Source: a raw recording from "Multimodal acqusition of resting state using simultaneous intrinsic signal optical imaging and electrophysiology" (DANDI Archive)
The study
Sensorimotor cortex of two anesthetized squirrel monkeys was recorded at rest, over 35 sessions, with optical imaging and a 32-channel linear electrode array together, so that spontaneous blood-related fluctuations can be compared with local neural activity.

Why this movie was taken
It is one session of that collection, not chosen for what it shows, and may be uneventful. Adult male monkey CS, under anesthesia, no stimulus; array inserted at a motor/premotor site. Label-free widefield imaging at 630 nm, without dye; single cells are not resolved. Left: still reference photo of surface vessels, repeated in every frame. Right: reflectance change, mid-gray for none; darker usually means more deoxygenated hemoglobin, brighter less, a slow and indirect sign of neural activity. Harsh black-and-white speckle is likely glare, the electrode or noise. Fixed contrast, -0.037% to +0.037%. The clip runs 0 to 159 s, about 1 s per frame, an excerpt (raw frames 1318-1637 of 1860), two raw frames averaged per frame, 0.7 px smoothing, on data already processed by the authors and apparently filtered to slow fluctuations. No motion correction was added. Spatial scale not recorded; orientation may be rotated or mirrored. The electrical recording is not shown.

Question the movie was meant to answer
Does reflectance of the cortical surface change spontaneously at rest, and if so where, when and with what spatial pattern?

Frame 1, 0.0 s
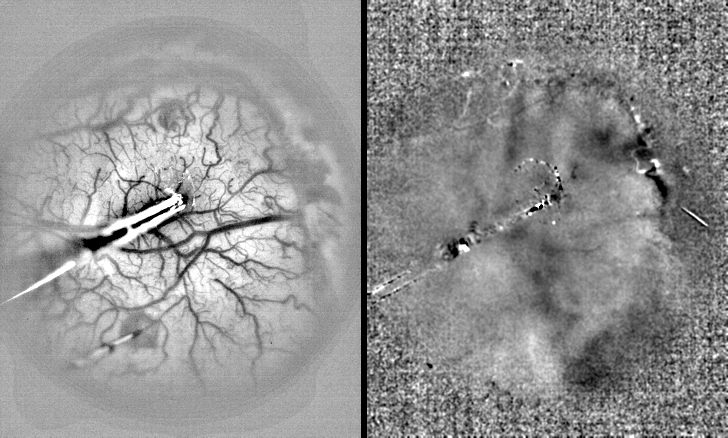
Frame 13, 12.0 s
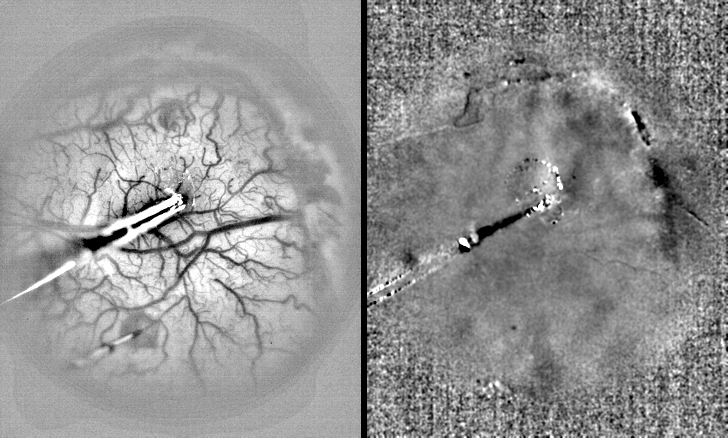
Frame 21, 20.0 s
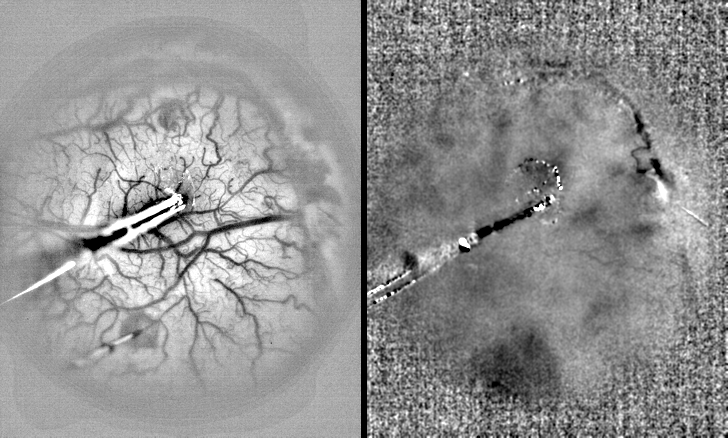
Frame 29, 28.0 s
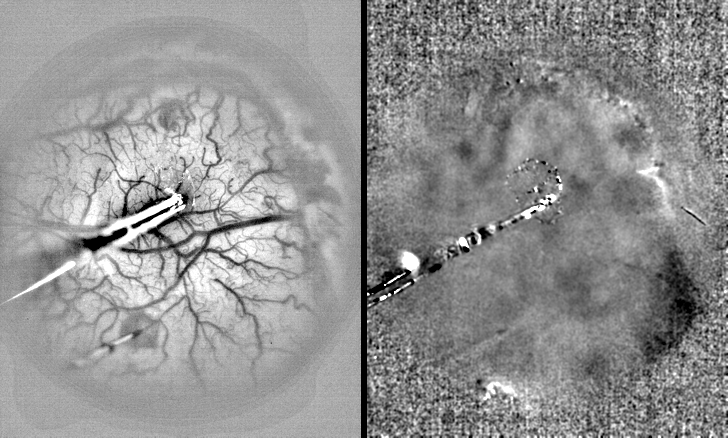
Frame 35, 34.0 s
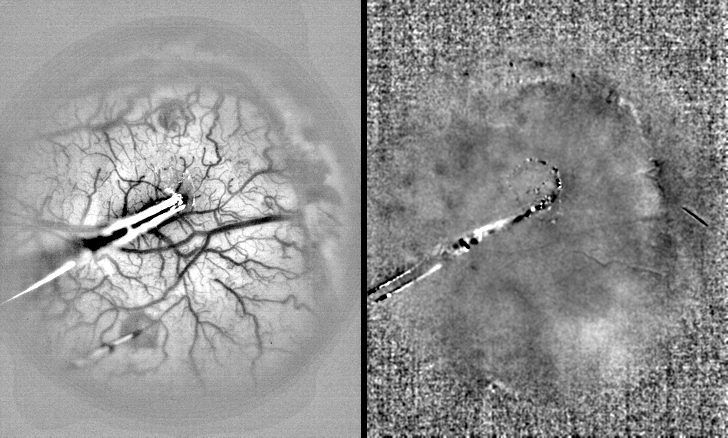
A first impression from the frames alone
The multi-patch oxygenation map of 0-4 s appears to return almost whole at 89-90 s. Seen: at 0-4 s the array-base side is pale, a dark streak runs beside the fixed border, a dark patch sits at the far margin on the branching-vessel side, and tissue beyond the array tip holds a dark focus with a second one nearer the margin at 4 s. At 89-90 s all of these are present in nearly the same places and with the same signs. The 159 s map shares part of it: pale base side, dark patch at the border, small dark spot beyond the tip. The maps at 22, 36-41 and 81-84 s look partly inverted along the border. The notes treat the beds as separate and out of step, and track only the border. Inference: part of the resting activity may be one recurring spatial state that switches sign, as expected for a fixed vascular or functional network rather than independent vasomotion in each bed. Alternative: 89-90 s follows the 79 s jolt, so a similar jolt shortly before the clip, with the same filter rebound, could leave the same map. This was judged by eye on sparse frames.

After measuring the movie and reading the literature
One resting blood pattern returns, and flips sign
In resting, anesthetized monkey cortex, most of the patchwork of darker and paler tissue seen in the first seconds comes back about 88 seconds later, but once allowance is made for picking the best-looking match, this is no more recurrence than a few strong, slowly fluctuating blood patterns produce by themselves.

Two tests that the claim needs could not be run: the full 1860 frames and the array recording. What follows concerns a 160 s excerpt.

In this resting, anesthetized monkey the first reader saw the patchwork of 0-4 s return at 89-90 s. It does, in 3 of 4 cortical regions. Frame 3 correlates with frame 91 at 0.67 and frame 1 with frame 90 at 0.59; the upper-left region matches only at 0.32. The inversions are real too: -0.77 for frames 1 and 21, -0.65 for 37 and 90. None of this comes from subtracting means.

Is it more than ordinary? It is more than smooth noise: 0 of 200 smooth fields without fixed geography came near. It is not clearly more than the cortex's own covariance. Surrogates keeping all cross-spectra give as much recurrence movie-wide (p = 0.47) and as good a late match for the opening frames (p = 0.17). Against that reading, the pair picked by eye is unusual if selection is ignored (p = 0.001-0.010). My first null was miscalibrated in favour of the ordinary reading, and I withdraw it.

A pattern learned without the opening and the jolt projects on frames 3, 81 and 91 at 0.65-0.77 in size, with both signs, but removing it takes away only about half of the match. A single wandering mode is thus the main, not the whole, account. Nor is it permanent: after 97 s its energy share falls from 25-45% to 6-8% (p = 0.006). That is one post hoc event after a jolt, absent in 5 of 5 other movies.

In the other movies, recurrence beyond smooth noise held in 5 of 5, but a stable dominant pattern in only 2 of 5, so I claim no general rule about fixed maps.

The jolt near frame 80 is not the source: the pattern is as strong at frames 23 and 39 with almost no displacement, and motion regression leaves 0.60 and 0.51. The authors' slow filter rings on both sides of the jolt and probably enlarged the 89-91 s swing. Filtering also favours sign reversal and leaves few independent cycles; two-frame averaging is negligible at this speed, clipping was masked, and the excerpt limits any count of returns.

Cause is untested. The border lies roughly between vessel trees yet crosses a trunk. Vasomotion along arterial territories is known in rats (PMC12715225). The nearest opened paper, PMC11949950, shows linear surrogates reproducing apparent states in human fMRI; only the monkey imaging example is new. The record does not mention it.

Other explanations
1. Displacement with filter rebound: main cause about 8%, contributor to the size at 89-91 s about 50%. For: real jolt (index 1.36 at frame 80, median 0.108); its trace has lobes before and after (-0.27, -0.35), so the authors' filter rings; PC1 swings to -0.65 of peak afterwards; regressing motion lowers the match to 0.60 and 0.51 and removes 19% of variance. Against: PC1's trough (frame 91) is larger and 4 s later than the motion lobe (frame 87); the mode is as strong at frames 23 and 39 with motion 0.07 and 0.04; motion at frames 1-5 is 0.08-0.13, about median. An earlier jolt before the clip could not be inspected.
2. Chance resemblance of smooth fields, about 2%: 0 of 200 surrogates.
3. A discrete state that returns more than covariance predicts, about 10%. For: uncorrected p = 0.001-0.013. Against: p = 0.17 after allowing any late match, 0.47 movie-wide.
4. Independent vasomotion in each bed, about 5%: PC1 takes 32% of variance vs 10.6-14% in geography-free fields. Beds may still be partly independent: 68% of variance lies outside PC1.

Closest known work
Nearest opened: PMC11949950 (passages): state features of human fMRI, including co-activation patterns in work it cites, are reproduced by linear stationary surrogates. Same logic and outcome; differs in method, species and scale. Left as new: only this example in monkey intrinsic imaging.
PMC13041960 (passages): human fMRI near-Gaussian within a scan but non-stationary; parallels the late fading.
PMC12715225 (passages): vasomotion near 0.1 Hz in anesthetized rat cortex aligned to middle cerebral artery territories, HbR to draining veins; differs in faster rhythm and travelling pattern.
PMC5648115 (passages): infraslow hemoglobin and calcium connectivity agree in mice.
PMC6284571 (passages): transient calcium coactivations convert into similar hemodynamic patterns, mouse.
PMC10518810 (not opened): squirrel monkey resting fMRI networks.

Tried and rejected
Independent-phase surrogates: the first version also wrapped frame 160 onto frame 1; the null inflates recurrence, so it was replaced by shared-phase surrogates. Spatial-mean or time-mean removal as the maker of match and inversion: rejected, values unchanged without it. Jolt as sole cause: rejected. Independent patches: removing one fitted component abolishes the match, but it was fitted on these frames, and the held-out mode removes only about half. Border as a simple vessel edge: not supported. The motion index is relative: its fit explains at most 20% of fine detail.

